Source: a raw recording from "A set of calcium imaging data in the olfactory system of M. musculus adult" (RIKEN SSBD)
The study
In vivo two-photon calcium imaging at several stages of the adult mouse olfactory system (sensory neuron cell bodies, their axon terminals in glomeruli, mitral/tufted cells), comparing activity during nasal airflow and during odors at several dilutions.

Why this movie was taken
It is one trial of a concentration series that also includes acetophenone mixtures, other guaiacol dilutions and blanks. The mouse is living and tracheotomized, with artificial sniffing, one cycle per 0.6 s (inferred). GCaMP3 reports calcium in mitral/tufted cells, inferred to be dendrites in glomeruli. The odor is a mixture containing guaiacol, 1:2700 (inferred from the file label; proportions unknown). Stimulus times are not recorded; onset at about 55 s is inferred from other trials, and the end is unknown. Both panels show the same 509 x 24 µm strip. Top: fluorescence in gray, lightly smoothed. Bottom: dF/F against the mean of 48-53 s, 4 µm blur: black no change, red +30%, yellow +80%, white +150% or more, blue -25%, cyan -50%. 207 frames, 0.106 s apart, each the mean of 3 scans, cover 48.0-69.8 s of a 73 s recording. No motion or bleaching correction; detector offset not subtracted.

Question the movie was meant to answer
Does calcium in the strip change during the trial, where, when and in which direction, and does it follow the sniff cycle?

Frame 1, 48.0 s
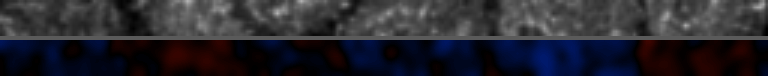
The strip most likely crosses a row of glomeruli in the olfactory bulb, where sensory axons expressing the same odorant receptor excite the apical dendrites of mitral and tufted cells. GCaMP3 fills those dendrites, giving six domains of grainy neuropil, each roughly 60-95 µm across, which fits the median glomerular diameter of about 78 µm in young adult mice (PMC12686850). The dark gaps between most of them are probably unlabelled periglomerular cells, glia or vessels.

In other work, sensory neurons respond to air pressure as well as odor, and this drives respiration-locked activity in the bulb (PMC8007577), so glomeruli can be rhythmically active without odor. Odor adds receptor-specific excitation, while reduced sensory input or local interneurons can suppress mitral/tufted cells. The guaiacol-containing mixture, expected near 55 s, therefore tests which glomeruli gain calcium, which lose it, and whether a sniff rhythm of 0.6 s persists.

At present the dendrites are in their pre-odor state, with artificial sniffing presumably running. Calcium lies close to its baseline mean, but not uniformly: the second domain in the row and the one at the far end are slightly above it, while the fifth, just before that last one, is most clearly below. Because these offsets roughly follow domain borders, glomeruli may be at different points of ongoing or sniff-locked activity. One frame cannot separate that from noise, slow drift or slight tissue movement.

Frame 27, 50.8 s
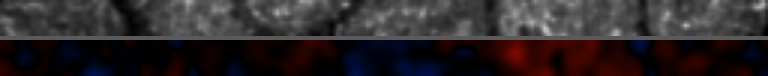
Before odor, the mitral/tufted dendrites are already cycling, and neighbouring glomeruli keep different phases. The second and third domains sit above baseline at 48.4 s while the fourth and fifth sit below; at 49.4 s this reverses, and at 50.3 s it reverses back. By 50.8 s the fifth is high again, just after the fourth has peaked and fallen, with the second near baseline. Swings are small, about 10% or less either way when averaged over a domain, and fill whole domains up to their borders.

Arranged by position in the inferred 0.6 s sniff, these moments form a consistent sequence, with the second and third roughly half a cycle from the fourth. That fits airflow-driven input, perhaps mechanical, reaching each glomerulus with its own delay; local inhibition could also shift the phase. Depth movement of the tissue could still contribute, although the domains hold their positions.

Slow drift is now unlikely to explain the first offsets.

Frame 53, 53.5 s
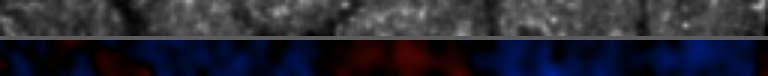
Before odor, mitral/tufted dendrites keep cycling with the sniff, and the glomeruli form a staggered sequence rather than two opposed groups. The fourth domain is high at 51.2 and 51.7 s, about 10% below baseline at 52.1 s and high again by 53.5 s. The second and third do the reverse, rising together at 52.1 s.

Folded on the inferred 0.6 s sniff, matching phases give matching patterns: 51.7 resembles 53.5 s, and 50.8 resembles 52.6 s. The first and fourth domains rise first, the fifth about 0.1 s later, then the third and the second about 0.3 s after the fourth; the sixth is weaker and less clear, but peaks near the third.

Different airflow sensitivity or delays among the sensory inputs, refined by local inhibition, could produce such staggering. Opposite changes in adjoining glomeruli make uniform tissue movement a poorer explanation, without excluding it. No sustained rise or fall suggests that odor has arrived.

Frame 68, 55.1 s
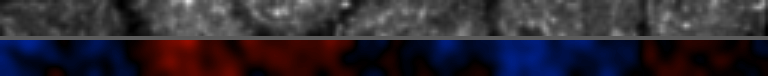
Mitral/tufted dendrites are still following the sniff, and nothing yet requires an odor response. The fourth domain falls from above to below baseline after 53.5 s, is above it again with the first at 54.8 s, and falls back by 55.1 s. The second and third do the reverse, dipping at 54.8 s and rising together by 55.1 s, one of their clearest rises so far. On the inferred 0.6 s cycle this matches their rise at 52.1 s, so airflow-driven input explains it without odor. Although it coincides with expected onset, one high phase cannot show recruitment; a rise lasting through a whole sniff would.

The fifth domain behaves differently: it still pulses once per sniff, but its whole range has slipped downward, from about 10% below baseline to little more than baseline at its peaks (53.7, 54.2 and 54.9 s). Its rhythmic input therefore persists while its resting calcium sinks. As this starts before expected onset, slow spontaneous variation or a small focus shift is as plausible as early odor-evoked suppression.

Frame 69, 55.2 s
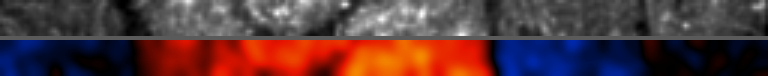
Odor has most likely reached the sensory neurons and is now driving a specific set of glomeruli. Within one 0.1 s frame, mitral/tufted dendrites throughout the fourth domain go from near baseline to roughly 45% above it on average, while the third climbs to about 30% and the second to nearly 20%. All three exceed any of their earlier airflow-driven swings, which stayed within about 10%. The fourth does so at a phase when it had been only near baseline (52.2 s), so a strong new input has overridden its rhythm.

The response is selective: it stops sharply at the border with the fifth domain, which remains about 10% below baseline, and the first is still slightly low. Receptors feeding the fourth, third and second glomeruli probably bind a component of the mixture, though which one cannot be told. Tissue movement would hardly respect these borders. Later frames must show whether the rise persists between sniffs, and whether the fifth is actively inhibited.

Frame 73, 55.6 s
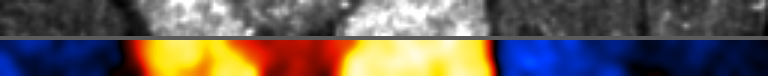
The odor response is now strongest in the second and fourth glomeruli, with the third joining more modestly. Mitral/tufted dendrites of the fourth climb from about 45% to roughly 120% above baseline. Those of the second lag by less than 0.1 s, reach around 90% at 55.5 s, then ease slightly. The third peaks near 40% at 55.3 s and falls to about 20%, a swing several times larger than any before odor, so weaker odor input is likely, perhaps cut short by inhibition.

The lag could reflect different receptor affinities or odor arrival times. This is less than one sniff, so persistence is still untested.

The fifth glomerulus sinks to almost 20% below baseline and the sixth slips slightly below it. The first stays low at 55.4 s, one inferred sniff after its rise at 54.8 s. Loss of that expected peak favours odor-driven suppression. Local interneurons could cause it, but so could less sensory input: in other work, suppressed calcium in mitral/tufted cells was nearly always accompanied by reduced glutamate input (PMC8059884). The fifth's decline began before expected onset.

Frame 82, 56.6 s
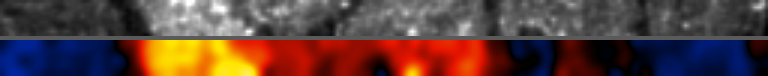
The odor response now splits by glomerulus. Mitral/tufted dendrites of the second are re-excited sniff by sniff: calcium falls from about 90% above baseline to 35% near 56.0 s, returns to about 80% near 56.3 s, then eases. The fourth instead declines from roughly 120% to 25% with no second peak. Because the second rebounds, odor has probably not left. The fourth's inputs may be adapting or its dendrites receiving growing inhibition, and slow GCaMP3 decay would smooth its fall.

The third keeps cycling, near 35% at 55.8 s and 30% at 56.5 s but low around 56.2-56.3 s, as the second peaks. Before odor these two rose together. The second's peak still falls at its old place in the sniff, whereas the third's now comes about 0.2 s late, so odor has apparently delayed the third.

The first stays about 10% below baseline at 56.0 and 56.6 s, when sniff peaks were expected, which strengthens the case for suppression. The fifth partly recovers at those same moments, reaching baseline by 56.6 s, so its suppression is weaker or lifting and its rhythm persists.

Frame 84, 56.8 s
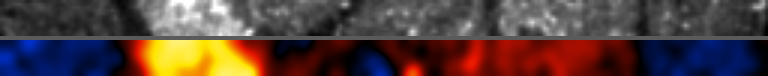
The odor response is now concentrated in the second glomerulus. Its mitral/tufted dendrites make a third rise, from about 70% to 85% above baseline, roughly one inferred sniff after the 56.3 s peak. They had dropped less between sniffs than at 56.0 s, so input is probably repeating before calcium clears.

The fourth, initially the strongest responder, falls to near baseline, except along its border with the fifth and at one bright spot, perhaps a single process. Odor evidently still drives the second, so this favours adaptation or local inhibition of the fourth over odor leaving. The third falls to about baseline as the second rises, keeping them out of step.

The fifth climbs to about 15% above baseline, nearly twice its highest pre-odor peak. It follows the fourth's 56.6 s phase by 0.1-0.2 s, close to its old place in the sniff, so its earlier suppression was transient and weak odor excitation probably now adds to the airflow rhythm. The first and sixth stay about 10% below baseline.

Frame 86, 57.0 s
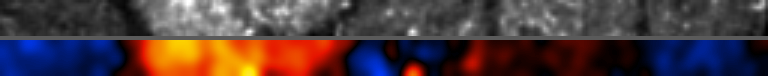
The third glomerulus now takes its turn: its mitral/tufted dendrites climb from baseline to about 15% and then roughly 35% above it within 0.2 s, filling the domain, while those of the second fall from 85% to about 55%. By its pre-odor timing the third should have peaked near 56.8 s, so this pulse is about 0.2 s late, and it is several times larger than any before odor. The sniff still paces it, but odor input, later or stronger than the airflow input, probably drives it; delayed release from inhibition could also retime it. The second's latest peak was brief, so its odor drive still arrives in sniff-locked pulses.

The fourth sinks slightly below baseline in places, most clearly beside the third, while its bright spot and its border with the fifth stay raised. This is near the trough of its original rhythm, so the dip alone does not show lost input; failure to rise at about 57.2 s would. The fifth falls to near baseline after its peak. The first and sixth remain below baseline, consistent with maintained suppression.

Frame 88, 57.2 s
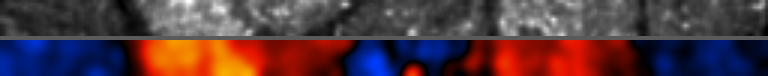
The fifth glomerulus takes the next turn in the sniff sequence, while the fourth misses its own. Mitral/tufted dendrites across the fifth go from about 7% to just over 20% above baseline, almost all in the last 0.1 s. This is more than at 56.8 s and over twice its pre-odor peaks, so odor probably excites it now, on top of the airflow-driven input.

The fourth should be high now, whole sniffs after 54.8 s, yet most of it sinks about 5-15% below baseline; only its bright spot and the edge beside the fifth stay raised. Its rhythm has apparently been silenced after the strong response. Inhibition could do this, but adapted or depolarization-blocked sensory neurons would also abolish the peak.

The third falls from about 35% to 17% after its brief peak, while the second settles near 50%, awaiting its next pulse. The first also misses its peak, prolonging its apparent suppression, and the sixth stays slightly low.

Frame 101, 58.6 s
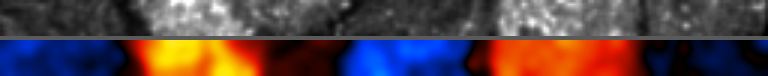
The sniff cycle still paces the odor response, but its balance shifts from glomerulus to glomerulus. Mitral/tufted dendrites of the second peak at 57.4, 58.0 and 58.6 s, one inferred sniff apart, with peaks easing from about 80% to 70% above baseline. The third rises between them (57.6, 58.2 s, and again after 58.6 s is due) and returns to near baseline each time, so the two remain out of step.

The fifth peaks about 0.1 s before the second, as it did before odor, and its peaks grow from about 30% to 40%, several times its pre-odor swings. Odor therefore probably drives it too, with delay; glutamate input that facilitates over successive inhalations is known in other glomeruli (PMC8059884), and release from inhibition could contribute.

The fourth sinks from about 8% to 20% below baseline with no visible pulse, including near 58.4 s when one was due, and its bright spot fades by 58.2 s. Lost sensory input or strong inhibition could each remove its ongoing calcium; focus drift is less likely while its neighbours stay high. The first remains low and without pulses, while the sixth comes close to baseline at 57.9 and 58.6 s.

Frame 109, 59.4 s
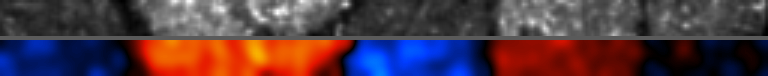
Odor-period activity is still paced by sniffing, but its weight is moving slowly from the second glomerulus toward the third. Mitral/tufted dendrites of the second fall to about 33% above baseline by 58.9-59.0 s, then reach only about 64% near 59.2 s, against 68% one inferred sniff earlier. Those of the third peak near 38% at 58.8 s, fall to about 7%, then climb to about 40% by 59.4 s, far above their pre-odor swings and slightly above the previous odor pulses. Adaptation of the second's sensory inputs, with growing odor drive or weakening inhibition in the third, could explain this.

The fifth peaks again near 40% at 59.1 s, so its growth has levelled off, and it falls while the second is still high.

The fourth stays just over 20% below baseline and misses another pulse due near 59.0 s, so its silencing is sustained. The first also stays low. The sixth barely exceeds baseline at 59.1-59.3 s, perhaps with a weak rhythm.

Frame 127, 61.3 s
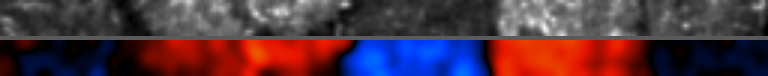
Odor-driven activity alternates from glomerulus to glomerulus with each sniff while its weight keeps shifting. Mitral/tufted dendrites of the third reach about 40% above baseline at 59.4, 60.1 and 60.7 s, falling to about 10% between. Those of the second peak between them, but ever lower: about 53%, 49% and 45% at 59.9, 60.4 and 61.0 s, with troughs deepening from about 30% to just over 20%. The fifth, about 0.1 s ahead of the second, holds near 40%. The second's decline over successive sniffs fits adapting sensory input, while steady peaks in its neighbours argue that odor is still being delivered.

The sixth hovers just above baseline when the fifth is high and near it otherwise, supporting a weak rhythm. The fourth stays nearly 25% below baseline throughout and shows no pulse, so its silencing outlasts several sniffs while neighbours still respond. The true loss is larger, because residual detector offset dilutes it.

The first, low until 61.0 s, returns near baseline at 61.3 s, close to a pre-odor peak phase. Its suppression may be lifting, but one frame cannot establish that.

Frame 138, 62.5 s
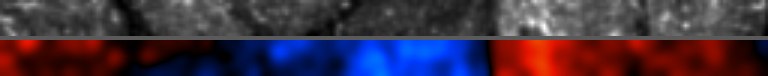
Odor drive is probably ending while sniffing continues. Mitral/tufted dendrites of the third glomerulus fall from about 25-40% above baseline at 61.2-61.3 s to baseline near 61.7 s and about 13% below it by 62.1 s, missing the pulse due near 61.9 s. Those of the second still peak at about 32% at 61.7 s, then lose their raised level but keep a small pulse, about 10%, at 62.2 s, near their pre-odor timing. Airflow-driven input thus survives in the second, while the third's inputs may be adapted or post-excitatory inhibition may hold it down.

The first rises about 9% above baseline at 61.9-62.0 s, dips, and rises to 10% again at 62.5 s, whole sniffs after its pre-odor peak. Its rhythm is back and already larger than before odor, which supports released suppression or rebound. The fifth peaks above 50% at 61.6 and 62.1 s, its strongest yet, before falling; the sixth follows with about 20% at 62.2-62.3 s. Disinhibition could explain both, as could lingering odor in the fifth.

The fourth remains nearly 25% low, so its silence appears to outlast the odor, favouring slow recovery over inhibition needing ongoing odor.

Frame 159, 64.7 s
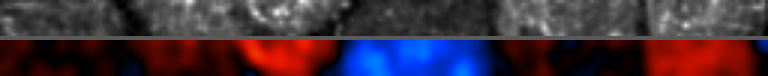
Mitral/tufted dendrites are regaining their sniff rhythm, one glomerulus after another, which supports odor drive having ended. Those of the third glomerulus stay about 14% below baseline at 62.8 s, make a first small pulse to 10% at 63.1 s, then reach over 20% at 63.7 s and about 27% at 64.2 s, with a dip at 64.0 s. This is several times their pre-odor swing. The pause thus lasted only about two sniffs; fading inhibition or recovering sensory axons could explain the return, and lingering odor could add to it.

The second pulses weakly, within about 10% either way. At 64.6 s it peaks about 0.2 s before the third, whereas before odor the two peaked almost together, so the third's altered timing outlasts the odor.

The fifth still peaks at 62.8 and 64.0 s but falls nearly to baseline between, losing its sustained elevation. The sixth now pulses to 25-30%, clearer than before odor, suggesting disinhibition or rebound. The first pulses to about 15% each sniff, some three times its pre-odor peaks, a second rebound-like gain.

The fourth remains 25% low without pulses, so its silencing is separate and much slower to recover; a focus shift confined to it is less likely.

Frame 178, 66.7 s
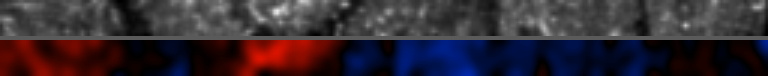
The fourth glomerulus is finally waking: its mitral/tufted dendrites lift slightly from about 25% below baseline near 65.0 and 65.5 s, to 15% below at 66.1 s, slip back to 20% low at 66.4 s, and by 66.7 s are 8-14% low, at baseline in places beside the third. These small rises come one sniff apart, whole sniffs after its pre-odor peaks and together with the first. Airflow-driven input is therefore probably returning on its original schedule, as sensory axons recover or inhibition fades.

The fifth moves the other way: after about 13% at 65.1 s its sniff pulses continue, but their peaks fall to about baseline and their troughs to 7% below it. This could be late adaptation or inhibition from reviving neighbours. The sixth still pulses at 65.8 and 66.4 s, but more weakly.

The second and third remain out of step: the second rises at 65.8 and 66.4 s, near its pre-odor phase, while the third peaks at about 25% at 65.4, 66.1 and 66.7 s, still 0.1-0.2 s late. The third's altered timing thus persists well beyond the probable odor period, while the first keeps its enlarged pulses.

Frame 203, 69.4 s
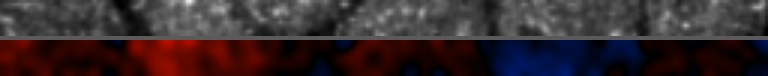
The fourth glomerulus recovers its sniff-driven response pulse by pulse. Its mitral/tufted dendrites are still about 15% below baseline at 67.1-67.2 s, then peak at baseline at 67.4 s, about 13% above it at 67.9 s, and nearly 25% at both 68.6 and 69.1-69.2 s, falling to or below baseline between. The pulses fill the domain, stop at the fifth's border, come one sniff apart at the original airflow phase, and coincide with the first as before odor. The last two exceed pre-odor swings. Recovered sensory input, with inhibition lifting, could produce this regrowth.

The third's peaks shrink from about 20% at 67.2 s to 15% at 69.0 s. By 69.4 s it is beginning to rise just after the second, so their opposition is weakening, though the third still lags by about 0.1 s.

The fifth keeps pulsing around a falling level: its peaks drop from about 6% above baseline at 67.5 s to just below it at 69.3 s, with troughs about 10% low. Inhibition spreading from the revived fourth could explain this, though its decline began before that recovery. The sixth remains weakly active, with one larger pulse near 68.2 s.

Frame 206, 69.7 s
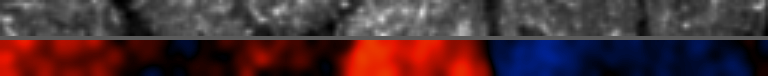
The fourth glomerulus pulses again, confirming that its sniff-driven input has been restored. Its mitral/tufted dendrites fall to about baseline at 69.5 s, then climb to about 12% and 28% above it by 69.7 s, filling the domain up to the fifth's border. This is one inferred sniff after the 69.1-69.2 s pulse and again coincides with the first, now near 16%, as before odor.

The second fades from about 13% to near baseline, and the third peaks at 69.5-69.6 s, only about 0.1 s behind it. Before odor the third led the second slightly, and during odor it trailed by roughly 0.2 s or more, so its shifted timing has partly relaxed but not returned to the original.

The fifth is in the low part of its cycle, about 10% below baseline, after peaking just below baseline at 69.3 s, so it still pulses around a lowered level. The sixth drops about 5% below baseline, partly its expected trough. Inhibition from the revived fourth, late adaptation or slow drift remain possible for the fifth, so recovery from the trial is still uneven across glomeruli.

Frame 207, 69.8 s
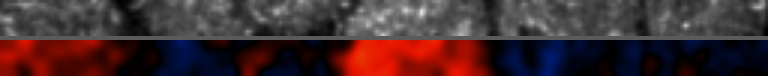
The row of glomeruli has returned most of the way to its pre-odor sniff pattern. Mitral/tufted dendrites of the fourth hold about 26% above baseline while the first eases to 14%, the second dips slightly below baseline, and the third falls to baseline except for a patch on the side facing the second. This resembles 54.8 s, when the first and fourth were high and the second and third low, so much of the original order of airflow-driven input is back. Two differences remain: the first and fourth pulse more strongly than before odor, and the third still runs about 0.1 s late.

The fifth rises from about 8% to 3% below baseline just after the fourth, its old place in the sequence, and the sixth also nears baseline. A single step this small is close to noise, but it fits the fifth's continuing weak rhythm.

Over the trial, the probable odor excited some glomeruli, silenced others and shifted sniff timing. Adapting or suppressed sensory inputs and local inhibition could all contribute; calcium alone cannot separate them.

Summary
In each glomerulus, sensory axons sharing one odorant receptor excite mitral/tufted dendrites, and local interneurons can restrain them. From 48 to 55 s, the dendrites of six neighbouring domains, probably glomeruli, cycled within about 10% of baseline in staggered order, as airflow-driven input would produce. At 55.2 s, probably odor arrival, calcium surged in the fourth, third and second; by 55.6 s the fourth had reached about 120% and the second about 90% above baseline, while the third peaked near 40%.

The responses then diverged. The second pulsed with the sniff at slowly falling strength until about 61.7 s. The fourth collapsed to baseline by 56.8 s and lay 20-25% below it, without pulses, from about 58.6 to 65 s. The third pulsed at 30-40%, about 0.2 s late and so out of step with the second; the fifth strengthened after an initial dip; the first stayed low and pulseless until about 61.3 s. Around 61.5 s odor drive probably ended: the second and third fell, the first resumed cycling with larger pulses than before, and the sixth began to pulse. The third paused for about two sniffs. The fourth's pulses returned faintly from 65 s and grew sniff by sniff to nearly 30% by 69.7 s. By 69.8 s most of the original order had returned.

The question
Calcium clearly changes, differently in each glomerulus. The second and fourth rise strongly (55.6 s); the fourth then falls below baseline (64.7 s) and recovers (69.8 s). The third and fifth show moderate, pulsed increases, the first a decrease followed by enlarged pulses, and the sixth mainly a late increase (64.7 s).

Sniff-following is well supported: pulses repeat every 0.60 s before, during and after the response, with different phases in neighbours (57.2 s), except while the first and fourth are silenced. Airflow was not recorded with the movie, so locking to it is inferred.

Controls support an odor cause. In the blank trial of the same strip the rhythm is present, with only smaller transient rises in the second and fourth after about 55.5 s and again in the fourth near 62 s; these suggest delivery switching or residual odor, and they agree with a delivery window of roughly 55 to 61.5 s. The blank shows no lasting silencing and no retiming of the third. The 1:8100 guaiacol-mixture trial repeats the main pattern. The answer is therefore clear for change, place and direction and good for sniff rhythm, but exact odor timing and cellular mechanism remain inferred. The neuropil stayed in place to within about 0.3 µm, so lateral drift is minor; small depth changes cannot be excluded.

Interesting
1. The strongest first responder, the fourth, loses even its airflow rhythm for eight to nine seconds while neighbours keep pulsing, and the same happens at 1:8100. Its sensory neurons may be adapted, suppressed or depolarization-blocked, or its dendrites inhibited. In other work, suppressed mitral/tufted calcium was nearly always accompanied by reduced glutamate input (PMC8059884), which favours a sensory component. The silence is clear; its cause is not. Imaging sensory axon terminals in the same glomerulus across dilutions, with and without GABA blockers, would help.

2. The second and third pulse nearly together before odor and oppose each other during it, because the third's pulses come about 0.2 s late while the second nearly keeps its timing. The third still lags the second by about 0.1 s at the end. Its delay recurs at 1:8100 and is absent in the blank. Later odor input or inhibition may retime it. I am confident of the shift, less of its mechanism. Faster imaging with recorded airflow and varied sniff rates would test it.

3. After probable odor offset, the sixth pulses to 25-30% and the first to about 15%, both several times their pre-odor size, suggesting disinhibition or rebound. The sixth's late rise also follows the 1:8100 trial and is absent in the blank; the first's pulses also grow somewhat late in the blank. Lingering odor could contribute. Measured odor offset and local interneuron silencing would distinguish these.

